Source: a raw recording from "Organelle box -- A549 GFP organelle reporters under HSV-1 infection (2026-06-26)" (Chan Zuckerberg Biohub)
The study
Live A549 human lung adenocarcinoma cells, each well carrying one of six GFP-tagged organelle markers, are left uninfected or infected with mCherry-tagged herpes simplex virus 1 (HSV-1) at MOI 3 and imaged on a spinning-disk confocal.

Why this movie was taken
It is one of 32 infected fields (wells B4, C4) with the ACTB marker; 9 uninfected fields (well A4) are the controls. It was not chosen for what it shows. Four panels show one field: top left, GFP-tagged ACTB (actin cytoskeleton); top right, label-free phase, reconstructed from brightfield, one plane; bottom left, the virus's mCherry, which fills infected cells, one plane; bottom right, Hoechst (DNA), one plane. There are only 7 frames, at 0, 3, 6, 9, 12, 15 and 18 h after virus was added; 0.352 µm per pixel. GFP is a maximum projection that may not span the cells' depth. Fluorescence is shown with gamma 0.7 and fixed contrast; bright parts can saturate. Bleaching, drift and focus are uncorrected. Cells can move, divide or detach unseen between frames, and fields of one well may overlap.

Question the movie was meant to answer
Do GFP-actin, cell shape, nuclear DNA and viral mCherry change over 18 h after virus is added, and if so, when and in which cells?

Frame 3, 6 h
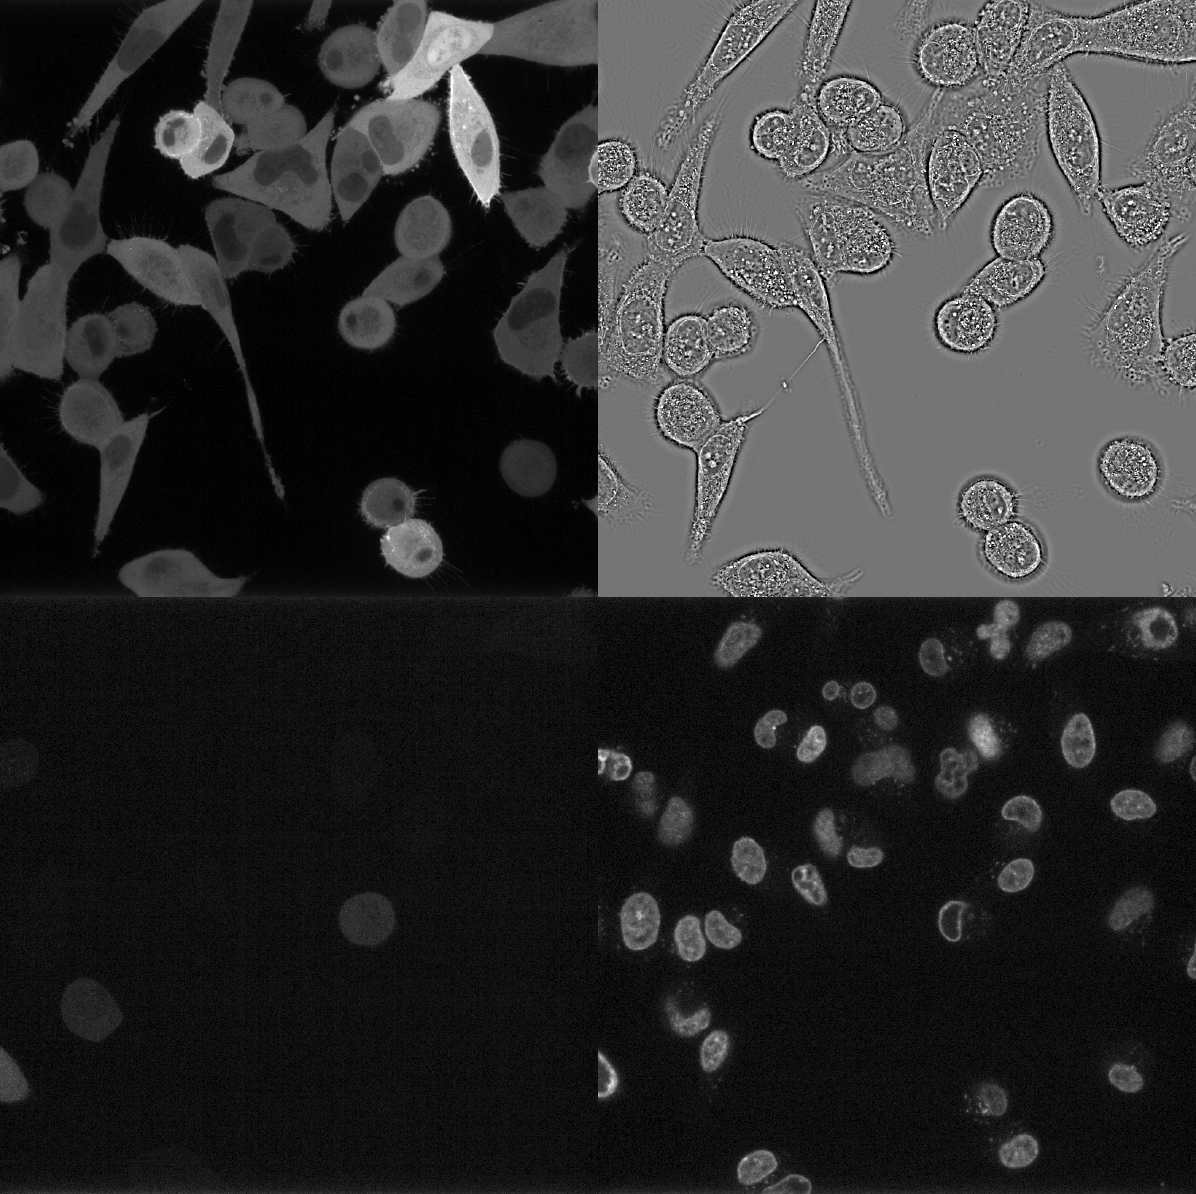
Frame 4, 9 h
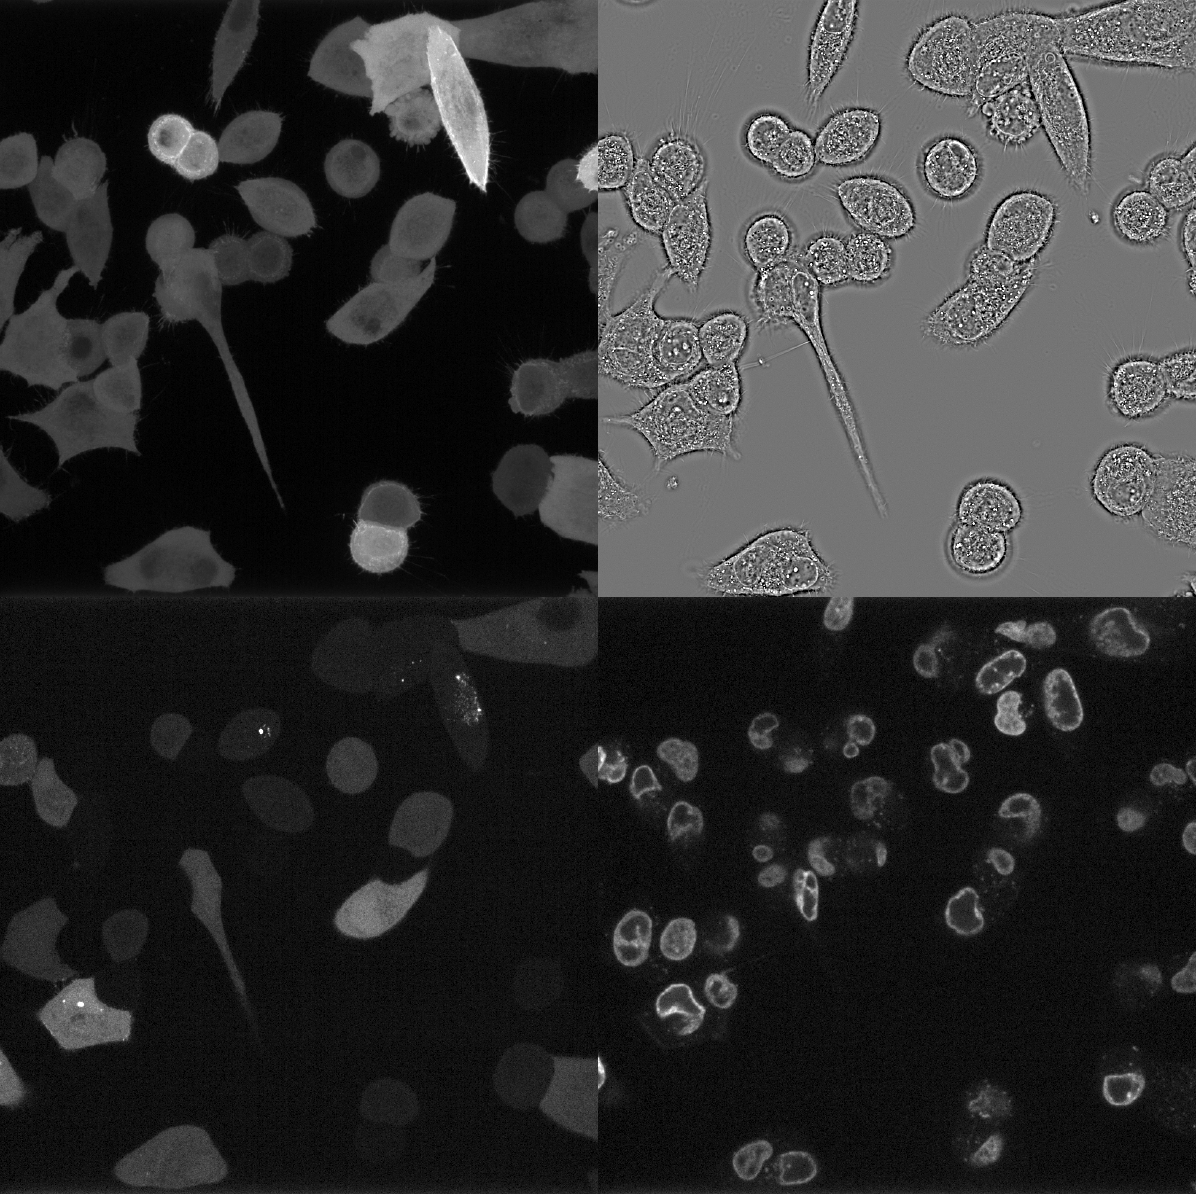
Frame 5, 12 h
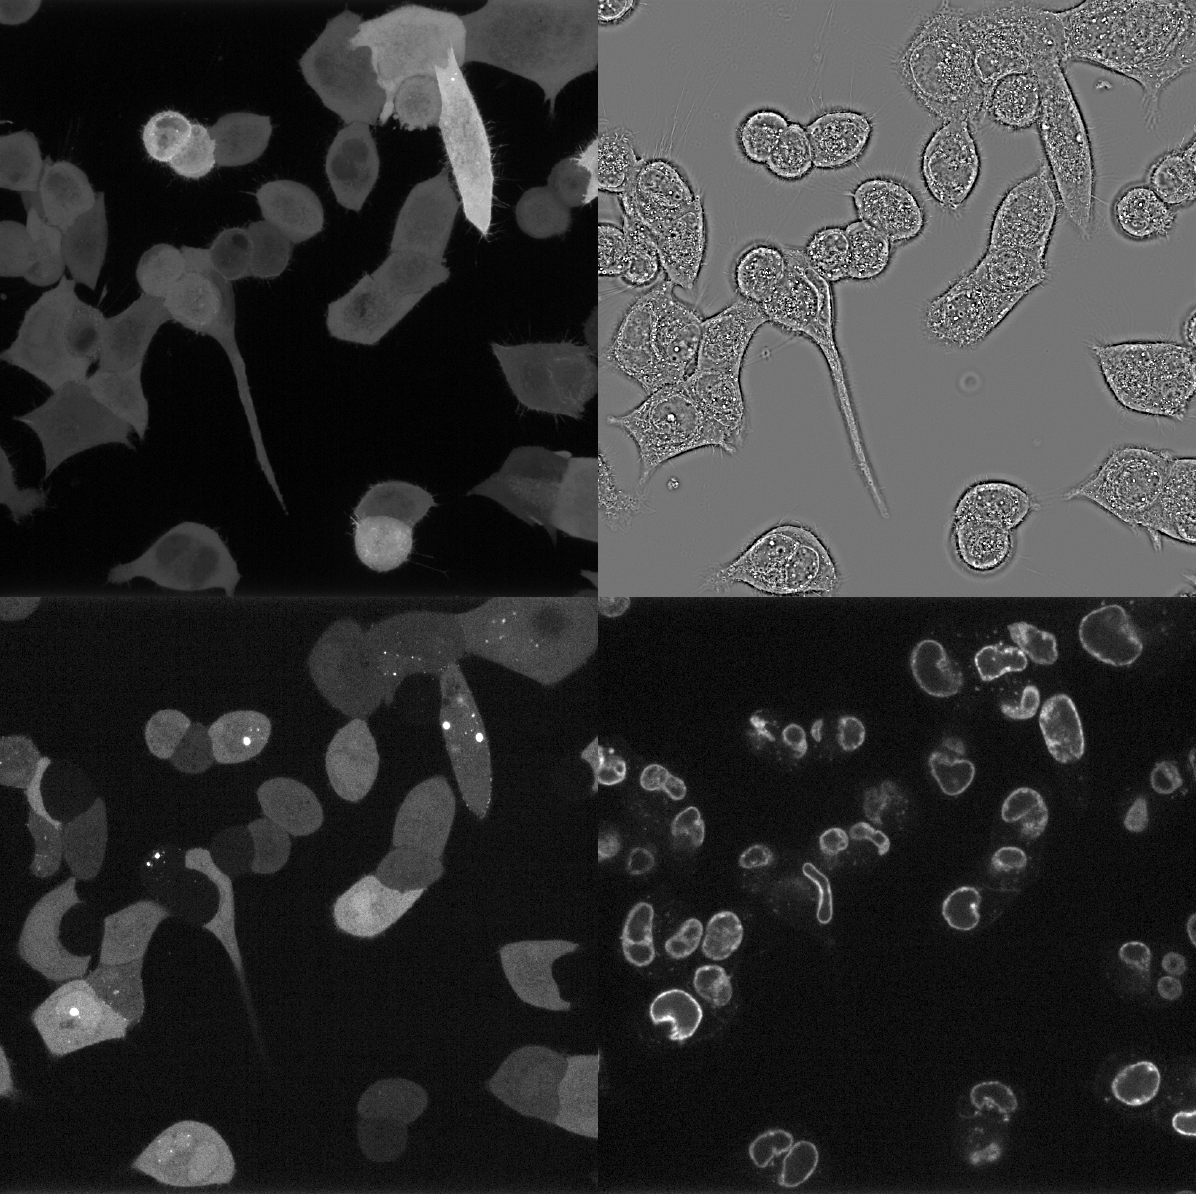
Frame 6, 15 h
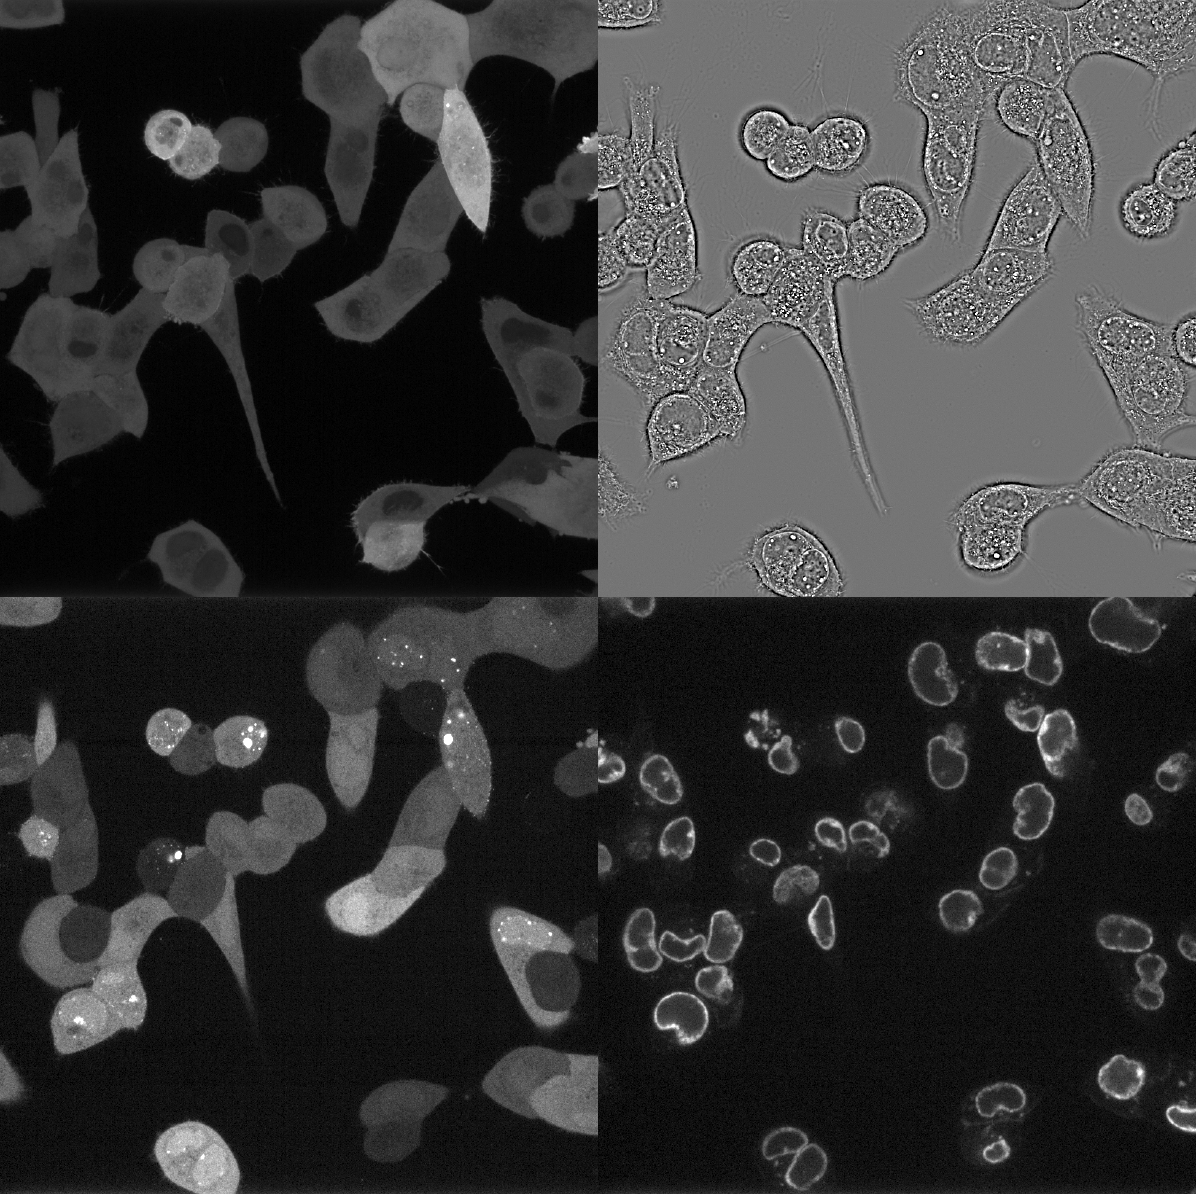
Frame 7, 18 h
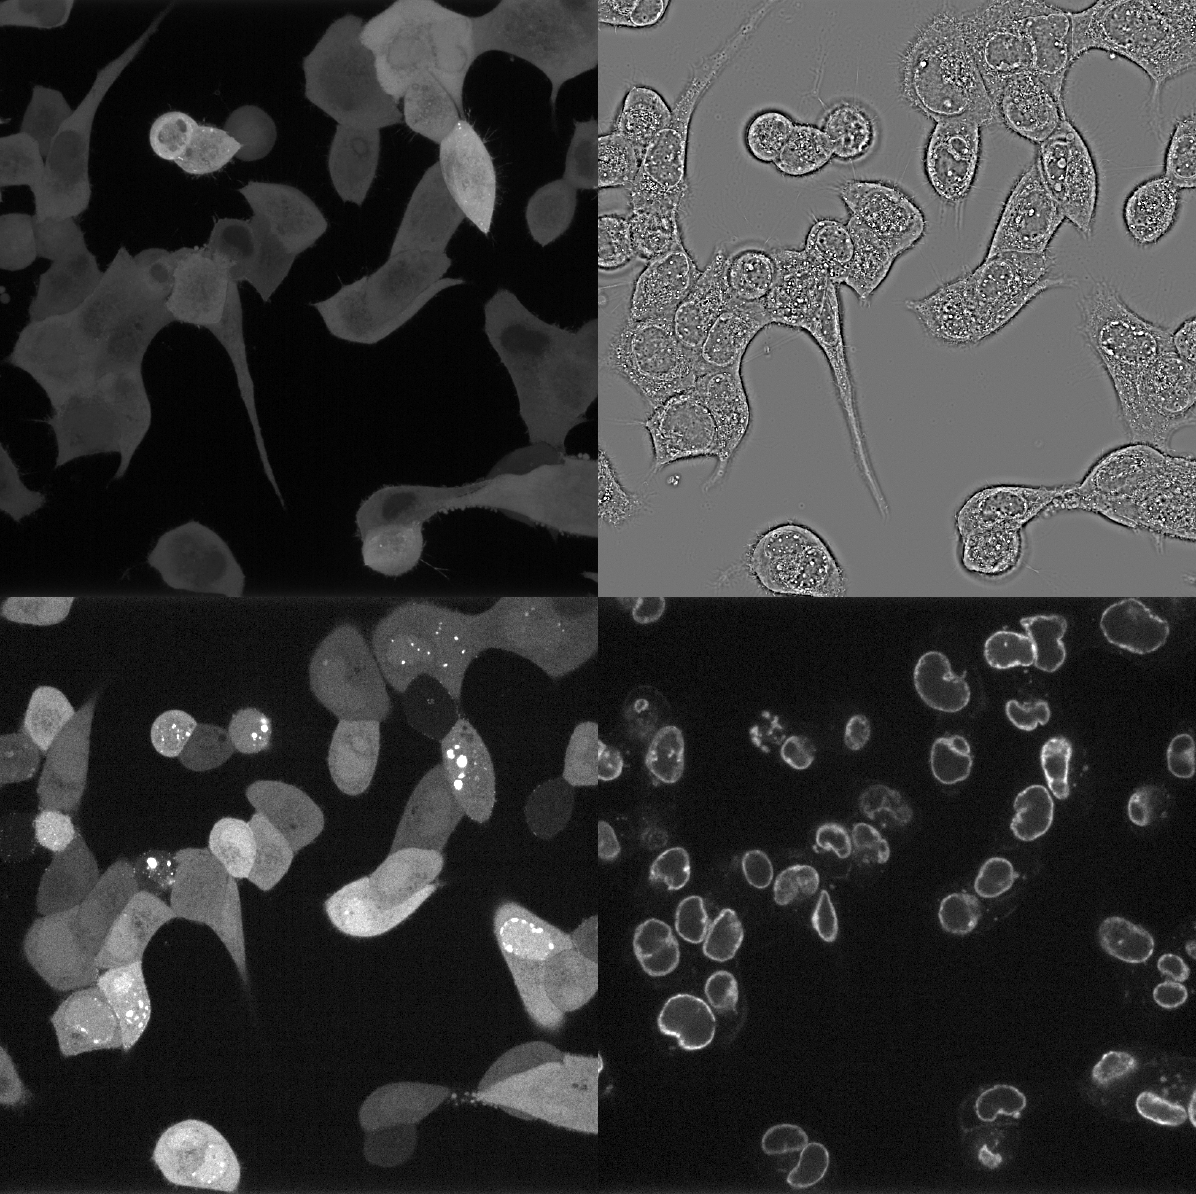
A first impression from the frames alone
Intranuclear mCherry puncta develop into a ring of deposits just inside the chromatin rim. Seen: at 15 h this nucleus has excess mCherry and several puncta; at 18 h larger puncta outline the nuclear periphery inside the Hoechst rim. The cytoplasmic deposits of other cells look different. Known: HSV-1 capsids assemble in the nucleus and leave through its inner membrane. Inference: a tagged structural protein could collect near egress sites or marginated chromatin, or reporter could aggregate and be pushed outward by replication compartments. Tag identity is not given.

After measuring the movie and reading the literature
Viral red deposits ring one infected nucleus
In one herpes-infected lung cell, bright clumps carrying the virus's red label lie around the inner edge of the nucleus at 15 hours and are larger at 18 hours; most infected nuclei with such clumps do not show a ring, and the clumps are most likely aggregated protein of a kind already known from tagged herpesviruses.

Herpes simplex virus builds capsids in the nucleus while its replication compartments push chromatin into a rim. The first reader saw virus-linked mCherry gather inside that rim in one cell. The pattern is real, in 1 cell followed over 15-18 h. It cannot be tested here for depth, capsids or tag identity: there is no z-stack, stain or EM, and the record names no fusion.

The cell is evenly red at 12 h. At 15 h it has 12 nuclear puncta, at 18 h 9 larger ones, with area going from 22 to 47.5 µm². Random placement of the same shapes seldom or never gives so peripheral a pattern (p=0.002; then 0 of 1,500), although stricter or centroid-only tests at 15 h are weaker (p=0.03-0.09). Saturation merges spots and hides growth.

The rim claim needs narrowing. At 18 h the deposits lie in or against the Hoechst peak, not clearly inside it. The mCherry-bright nucleus is smaller than the Hoechst nucleus and 2-3 pixels offset, as different planes or a movement between channels would give. Measured from mCherry's own nuclear edge, 11 of 12 and then 8 of 9 puncta lie within 1.5 µm, so they are peripheral either way. Single planes could still place material of a nuclear fold in this outline. No projection is involved in mCherry or Hoechst.

Across four infected fields at 18 h, 17 of 133 nuclei carry at least 4 bright puncta; 3 of 17 are edge-biased and only the target is ring-like by eye. At 15 h it is 4 of 14, and one more ringed nucleus, in field_B_4_0, is clear, but its large puncta are gone from the plane at 18 h. That speaks against a steady development. Two controls have no mCherry puncta.

I favour late aggregation of the mCherry product, perhaps held at the edge by a central replication compartment (about 60%; inference). Egress-site accumulation (about 15%) and out-of-plane perinuclear material (about 20%) remain. The partial match to phase-bright bodies at 18 h is modest and absent at 15 h. Outward pushing is not seen.

The kind of object is known: tagged VP26 makes nuclear aggregates resembling assemblons, often without capsids (PMC3432071; PMC4664988). What is left as new is one ring enlarging over 3 h. Stacks with lamin and capsid staining, and the tag's identity, would decide.

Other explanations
1) Capsids or tagged structural protein gathering at egress sites: about 15%. For: edge position, late timing, a second ringed nucleus. Against: deposits of up to 10 µm² with blur, interior deposits in most other nuclei, capsids mainly in chromatin-poor regions in VP26-mCherry infection (PMC8673650). Needs capsid stain or EM, which cannot be run.
2) Perinuclear or cytoplasmic material in folds of, above or below the nucleus: about 20%, raised after the second check. For: single planes, mCherry and Hoechst nuclear outlines differ by 2-3 px or more, and large puncta of the field_B_4_0 nucleus are gone from the plane 3 h later. Against: in the target, all puncta lie within the mCherry-bright nuclear area at both times, with few puncta pixels outside the nucleus.
3) Bleed-through, display or noise: below 5%. Saturation does enlarge and merge spots.
4) Outward pushing by replication compartments: movement is not seen; the puncta are peripheral when first visible and the 3 h gap hides earlier steps.

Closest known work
Nearest: PMC3432071 (opened, passages): HSV-1 with fluorescent VP26 forms nuclear aggregates that depend on tag, cell type and time; they resemble assemblons, prominent at 16 h, hold capsid proteins and often lack capsids. Same: late nuclear deposits in tagged HSV-1. Differs: tag known, Vero cells, fixed samples with correlative EM. Left as new: only the time-lapse of one peripheral ring enlarging, not described in the passages read.
PMC4664988 (opened, passages): review calling assemblons dead-end aggregates of capsid protein, seen also without a tag.
PMC8673650 (opened, passages): VP26-mCherry and Hoechst in live Vero cells at 4-12 h; single capsids, mostly in chromatin-poor regions.
PMC2913958 (opened, passages): GFP-UL35 virus with nuclear puncta; capsids gather near the nuclear membrane after CTMP-7 knockdown (EM).
PMC6681629 (opened, passages): homogeneous protein deposits in nuclei and cytoplasm with Us3-deleted HSV-1 (EM).
Ward 1996 was not opened; cited through PMC3432071.

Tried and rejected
Centroid-only depth test (p about 0.07-0.09); the rigid-placement test was added afterwards, and both are reported. Phase match as proof of dense bodies: absent at 15 h, modest at 18 h. Puncta in chromatin gaps: not supported. Automated count in a check: mixes cytoplasmic deposits and smooth bright nuclei, so not used; replaced by a check, which still has some of this contamination. mCherry-Hoechst mask-shift registration: spread too wide across nuclei (quartiles of several pixels) to correct with; a check compared outlines directly. First segmentation failed and was replaced.

